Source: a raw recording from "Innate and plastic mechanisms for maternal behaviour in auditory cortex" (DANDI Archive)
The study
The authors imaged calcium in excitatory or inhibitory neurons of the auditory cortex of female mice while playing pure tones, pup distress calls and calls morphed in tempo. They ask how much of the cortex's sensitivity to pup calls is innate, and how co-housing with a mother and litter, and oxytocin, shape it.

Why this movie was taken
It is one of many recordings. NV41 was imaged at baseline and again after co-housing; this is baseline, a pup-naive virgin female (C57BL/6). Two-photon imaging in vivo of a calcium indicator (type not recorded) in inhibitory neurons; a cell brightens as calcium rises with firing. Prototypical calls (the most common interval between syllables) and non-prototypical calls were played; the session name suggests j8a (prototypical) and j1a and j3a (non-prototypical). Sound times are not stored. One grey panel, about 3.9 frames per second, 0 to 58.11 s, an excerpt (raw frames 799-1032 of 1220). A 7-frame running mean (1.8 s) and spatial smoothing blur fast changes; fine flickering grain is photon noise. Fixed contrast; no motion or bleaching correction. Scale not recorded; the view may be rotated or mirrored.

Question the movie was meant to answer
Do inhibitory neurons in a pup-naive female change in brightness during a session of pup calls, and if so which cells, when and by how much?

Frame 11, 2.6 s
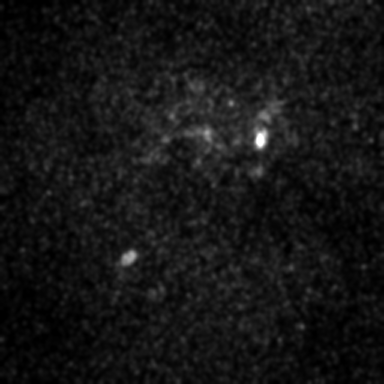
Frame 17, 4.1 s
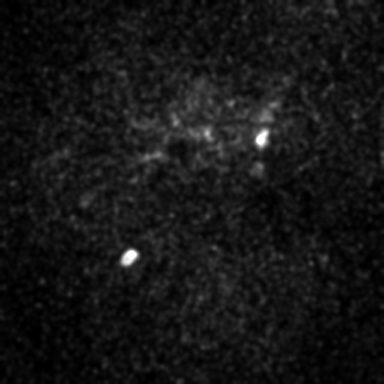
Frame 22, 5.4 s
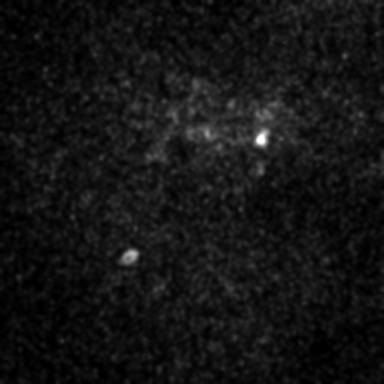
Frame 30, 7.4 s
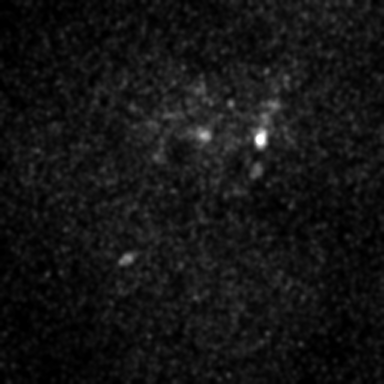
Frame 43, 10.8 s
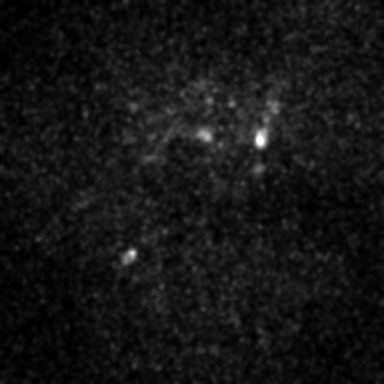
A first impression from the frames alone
Frames with a partly matched focal state suggest the oval cell's two brightenings contain real calcium, although both occur during tissue movement. Seen: the oval cell reaches the display ceiling near 4 s and 35.6-36.6 s. In both events the bent thread and dark gap become clear as the central spot dissolves, starting slightly before the oval cell brightens. The movie also holds partial controls. At 5.4 s and 37.6-38.1 s much of this field form persists while the oval cell falls. At 13.3 s and 44.8-45.1 s the gap and part of the thread are clear, yet the oval cell is only mid-grey or dim. Inference: depth alone does not set its brightness, so a burst is likely. Movement or arousal may accompany or drive the burst. The match is imperfect, because the central spot is stronger at 13.3 s than at either peak.

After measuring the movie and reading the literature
Two cell flashes during movement, probably real activity
One inhibitory nerve cell in one mouse's auditory cortex brightened about 3.6-fold twice, both times while the tissue was moving; it dimmed before the rest of the picture recovered, so it probably fired, but a change of focus alone is not excluded.

What could not be tested comes first. There is no calcium-insensitive label, z-stack, sound log or running log. One test failed its control: models built on quiet frames underpredict the oval cell's peaks (at most 273 of about 567 units), but they also miss the thread, a left-hand spot and the central spot during the same events. They therefore do not reach the event state and cannot by themselves show calcium.

In one pup-naive mouse, one isolated inhibitory neuron brightens twice, 3.7-fold at 4.1 s and 3.6-fold at 36.35 s. In both events the tissue shifts, a central spot dims, and a thread, a fibre and a left-hand spot brighten. The match with movement is not one to one: 2 of 6 movement episodes carry a peak, and the second largest gives only 1.63-fold.

Did the cell fire, or come into focus? Timing favours firing. The central spot stays below half until 6.7 and 42.0 s, while the cell is above half only until 4.9 and 37.9 s. The spot's drop follows the cell by 1.8 s in the first event and leads by 0.5 s in the second. A purely focal relation should keep the same order. Outside the peaks, none of 24 frames with a similarly dim central spot, and none of 48 at the peaks' lateral positions, exceeds 1.84-fold. At similar cell width, fitted height is about 1480 at the peaks and 812 in the first fall; two frames of the second fall remain at 1237. Somata are known to change relatively little with a few micrometres of axial shift.

Against this, no quiet frame reproduces either peak's whole field state, the two peaks resemble each other more, and the cell widens, so focus contributes. Two of the first reader's controls, 13.3 and 45.1 s, lack a clear thread. In the same mouse's other movies, brighter regions changed 1.10-1.88-fold around the largest movement, but dim ones up to 4.1-fold on unreliable baselines.

The running mean blurs timing below about a second but should not create a 3.6-fold rise or the 1.8 s lag. The excerpt may hide other events.

I put about 72% on calcium plus an optical part and 22% on focus alone. The cause is untested. The confound is well described (PMC7318612) and movement-linked auditory cortex activity is known. The source paper could not be opened. What remains is one cell, two events: a caution for analysing these uncorrected recordings.

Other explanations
1. Axial movement alone (about 22%). For: the peaks are the clip's most deviant field states; thread, fibre and spot (84,200) appear with them and are equally unpredicted by quiet frames; the cell widens; a model given the other event follows the time course, r 0.69-0.98 across settings, though it reaches only 313-453 of 567. Against: decay separates from field state, lag differs between events, equally dim central spot or equal lateral shift does not brighten it. Not excluded.
2. Sound-evoked, startle, arousal- or movement-linked firing: sub-cases of the calcium reading, inseparable without sound and behaviour times.
3. Thread and spot (84,200) are active processes rather than depth markers: possible; the spot is z 3.4 and 6.7 at the peaks but also raised near 41 s when the oval is about 1.5x. If so, the field-state models are contaminated by calcium. Not decidable.
4. Processing. The running mean broadens and lowers both peaks and blurs lags below about 1 s, so the 0.26 s lead and the decay constants are weak; being symmetric and the same for all structures, it should not create a 3.6x rise or the 1.8 s event-1 lag. Clipping was avoided in the fits; excerpting may hide further events in the other raw frames (799-1032 of 1220 seen). No splice-like step (frame difference 2.67-3.11 grey levels). Single-plane imaging itself could produce the rise: that is rival 1.

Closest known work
Nearest opened: PMC7318612 (passages): axial shifts of several um confound single-plane two-photon signals in behaving mice; somata are relatively insensitive, boutons are not; corrected with a second channel and z-stack. Same: the confound and the logic. Differs: synapses, visual cortex, independent z marker. Left as new: only this one cell in one uncorrected archive recording.
PMC10499203 (opened at passages): auditory cortex ongoing activity rises with locomotion speed in many cells, and putative fast-spiking units correlate more with speed. Differs: measured running; imaging of excitatory cells, electrical recording of fast-spiking units in rats.
PMC6751373 (opened at passages): movement and VIP activation in auditory cortex; cites raised firing of putative inhibitory units in movement. Electrophysiology.
PMC9518861 (abstract only): two-channel correction of motion artefacts.

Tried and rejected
Correlation maps were noise (E1-E2 r 0.10). Unnormalised pixel-distance matching was insensitive and replaced by a noise-scaled version. Quiet-trained model underprediction is demoted: its positive control fails for four other structures. My earlier statement that movement in the same mouse changes brightness only 1.7-1.8x is withdrawn: it holds only for brighter regions (1.10-1.88x), dim ones vary more. The strongest transient in rec_15980995 (5.5x at 52.2 s) came with fairly large displacement (2.4 px), although the same cell's 4.3x rise at 22 s did not. Motion-only regression explains 37% of oval variance but 52-56% of the central and brightest spots: a measure of confounding, not a test. Fifth other movie not opened.

